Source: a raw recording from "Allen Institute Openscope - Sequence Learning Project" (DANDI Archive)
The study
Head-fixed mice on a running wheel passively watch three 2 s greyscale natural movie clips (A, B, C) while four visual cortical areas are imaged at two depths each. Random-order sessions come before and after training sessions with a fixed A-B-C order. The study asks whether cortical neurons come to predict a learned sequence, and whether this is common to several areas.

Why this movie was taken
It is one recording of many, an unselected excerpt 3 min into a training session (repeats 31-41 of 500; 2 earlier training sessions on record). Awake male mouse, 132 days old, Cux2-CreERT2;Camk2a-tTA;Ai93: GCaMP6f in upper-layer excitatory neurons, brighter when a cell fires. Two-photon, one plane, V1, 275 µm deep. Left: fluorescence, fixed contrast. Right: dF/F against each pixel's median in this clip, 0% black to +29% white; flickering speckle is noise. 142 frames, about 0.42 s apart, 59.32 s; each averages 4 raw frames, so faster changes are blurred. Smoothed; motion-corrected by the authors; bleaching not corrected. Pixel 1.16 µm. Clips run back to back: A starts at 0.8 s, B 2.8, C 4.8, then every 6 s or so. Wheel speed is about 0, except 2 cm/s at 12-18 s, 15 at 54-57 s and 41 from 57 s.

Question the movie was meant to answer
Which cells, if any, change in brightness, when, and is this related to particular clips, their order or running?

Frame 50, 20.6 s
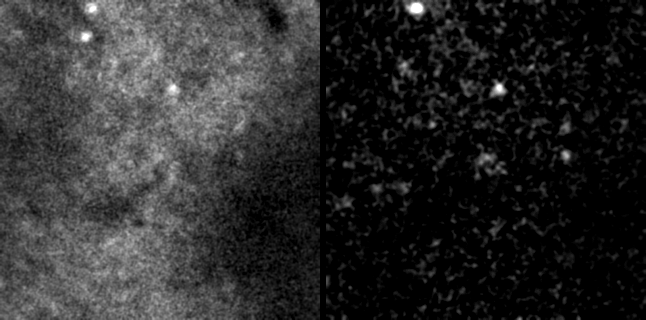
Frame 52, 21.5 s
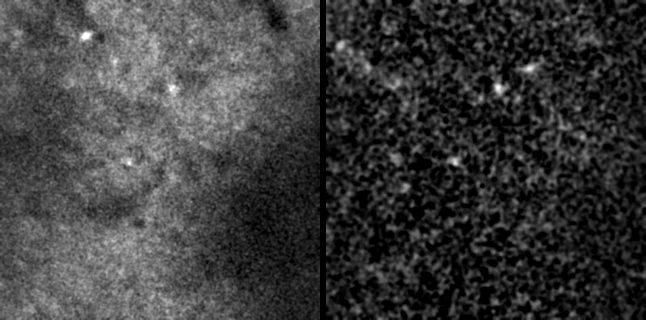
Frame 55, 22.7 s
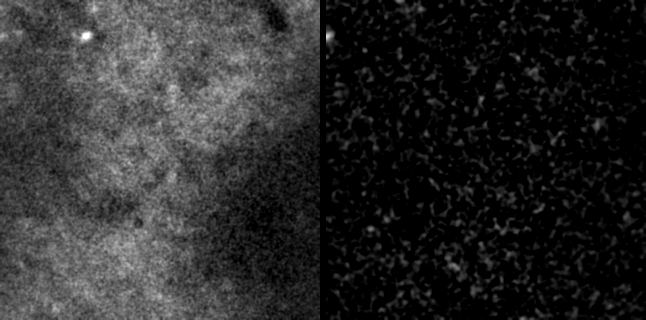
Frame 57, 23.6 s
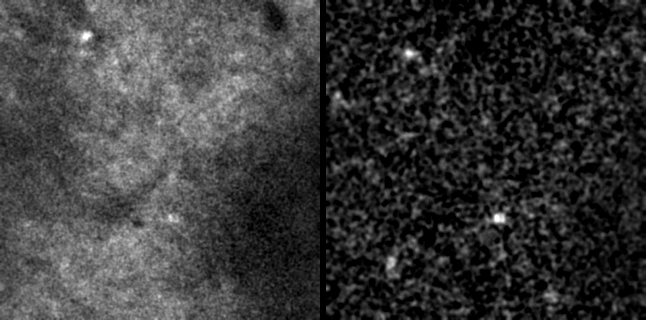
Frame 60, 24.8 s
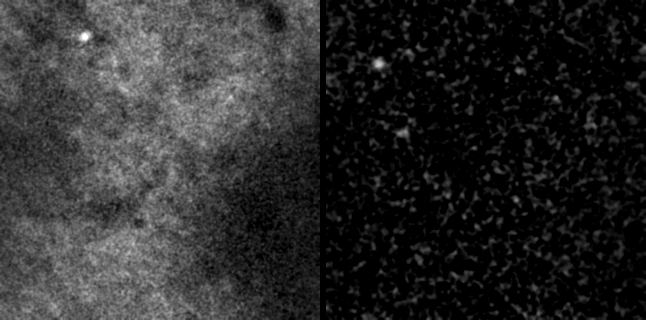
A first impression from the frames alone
A late-A site seems to join an already active late-A site partway through the minute, then returns in consecutive passes. Seen: the upper-edge site fires late in A at 20.6 and 26.5 s, when the notes record nothing from the side-edge site. The side-edge site then lights late in A at 32.4, 38.7 and 44.6 s. The contact sheet also shows a faint patch at the same place at 50.5 s, which earlier notes did not count, making four consecutive A passes. The two sites are lit together at 32.4, 44.6 and 50.5 s. Inference: this could be a cell whose response to A's content is gated by slow state, short-term facilitation over repeats, or a late-A subgroup forming during training. The random-order session five days later (six of nine A clips, whatever came next) favours content over prediction of B, but it does not explain the apparent onset within this minute. The passes are few, and the 32.4 s upper-edge patch looks elongated and slightly displaced from the 20.6 s site, so its identity is less sure.

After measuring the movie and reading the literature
A movie-tuned brain cell answers only some repeats
A spot in mouse visual cortex, probably one nerve cell, lit near the end of the same movie clip in 5 of 10 repeats and in 7 of 9 a few days later whatever came next, but it did not start at the time first reported, because a fainter earlier flash had been overlooked.

Untested first: response probability over all 500 repeats, pairwise correlation over many passes, and pupil or gaze as a cause cannot be run on these one-minute excerpts. The onset step, which could be tested, came out against the claim (p 0.14).

The first reader saw a late-A site near the side edge appear to join an already active upper-edge site. Both sites are real. The side site answers 5 of 10 A passes, the upper site 4 of 10, with 3 shared. But 'joining' rests on the side site being dark at 26.5 s, and it is not: a compact patch reaches z 4.0, above all 86 control positions, though a few shifted ROIs fall to 2.8. Conversely, the upper patch at 32.4 s lies 18 pixels away and is probably another structure. The upper site therefore leads by only one pass, then misses two that the side site answers.

The first four passes truly lack an event of the 26.5 s size: added +10% blobs mostly cross threshold, but +5% ones would be missed. The side response then rises to 38.7 s and falls to nothing by 56 s. Five consecutive hits are mildly unusual (p 0.024), but not once six recurrent sites are considered (p 0.23). Correlation with the upper site is 0.05 by Pearson, and 0.58 by rank (p 0.08).

The firmest result is from the same mouse five days later: the registered position responds late in 7 of 9 A clips, 0 of 4 B, 1 of 8 C and 0 of 8 grey, whatever follows (p 0.0001). Only 2 of 128 sites do this, one of them here. A few events fall outside late A. This favours A's content over prediction of B. An earlier session at 265 µm shows no response, perhaps through depth; learning between sessions is not excluded.

Why passes are missed is untested. Five of six recurrent sites are silent for two quiet opening passes (post hoc p 0.003; 0.019 for any adjacent pair), so slow state may contribute; yet the side site peaks when the field is quiet again. Facilitation fits poorly.

Averaging four frames and smoothing could hide brief or faint events, and the 29% display range helped hide the 26.5 s one. Neither makes a compact patch at a fixed place. The ten-pass excerpt, however, can by itself create an apparent onset.

The nearest opened paper (PMC8397750) already describes V1 movie episodes fixed in time and variable in gain. Nothing remains as new but one example. No source paper was found.

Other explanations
1. Slow state change shared by several movie-locked sites, as the cause of the missed passes (about 35%; overlaps with the main account). For: 5 of 6 recurrent sites are silent in passes 1-2 (within-site shuffle p 0.003; p 0.019 for any adjacent pair), when the field is quiet (10 and 13 active site-frames, then 74 and 56). Against: post hoc, sites selected for recurrence, and two have other phases of the cycle; the side site peaks when the field is quiet again (17-18) and only 1 of 6 sites responds on passes 6 and 7; it is silent with running at 55-57 s. Pupil not available.
2. Facilitation over repeats (about 4%). For: growth to 38.7 s. Against: loss afterwards; repeats 31-41 already; no build-up in random order, where the second A is strongest (z 9.7).
3. Training-formed late-A group or prediction of B (about 3%). Against: fires whatever follows A; joint passes 3 of 4 within chance (hypergeometric p 0.26, my arithmetic); Pearson 0.05. For: Spearman 0.58 and no response in the earlier session. No pre-training data.
4. Focus, motion or noise (about 3%). Against: compact, fixed place, local ring, reproduced in another session.
5. Gaze shifts moving the receptive field: plausible for the misses; eye position not available.

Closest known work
Nearest: PMC8397750 (Xia et al. 2021; passages opened): mouse V1 excitatory cells answer a repeated natural movie in sparse episodes fixed in time but unstable in gain; variable across trials, more so across weeks. Same: brief, fixed-phase movie response with variable gain, kept across days. Differs: 2 s clips, training in fixed order. Left as new: nothing beyond one further example.
PMC8397766 (Marks and Goard 2021; passages opened): V1 natural-movie responses drift over weeks; pupil size correlates with trial gain (r 0.31). Differs: time scale.
PMC10849505 (preprint; passages opened): multi-day sequence training in L2/3 V1, with sparser responses and tests of change within a session. Differs: gratings; no such unit in the passages read.
PMC9481246 (not opened; abstract opening): behavioural variability as a source of apparent drift.

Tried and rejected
Whole-trace circular shift as a null: a cycle-locked trace stays locked when shifted (p about 0.12), so each cycle was rotated independently (p 0.02 side, 0.03 upper; uncorrected for 322 sites). The 32.4 s upper patch as the upper site: rejected on centroid. A noise-correlated pair: not supported. rec_16015698 was used only as context: its mouse runs throughout and the shuffle expectation is high (11.4 of 28). rec_16015376 (other area and mouse) not opened. Positive controls: rec_16015076 and injected events.

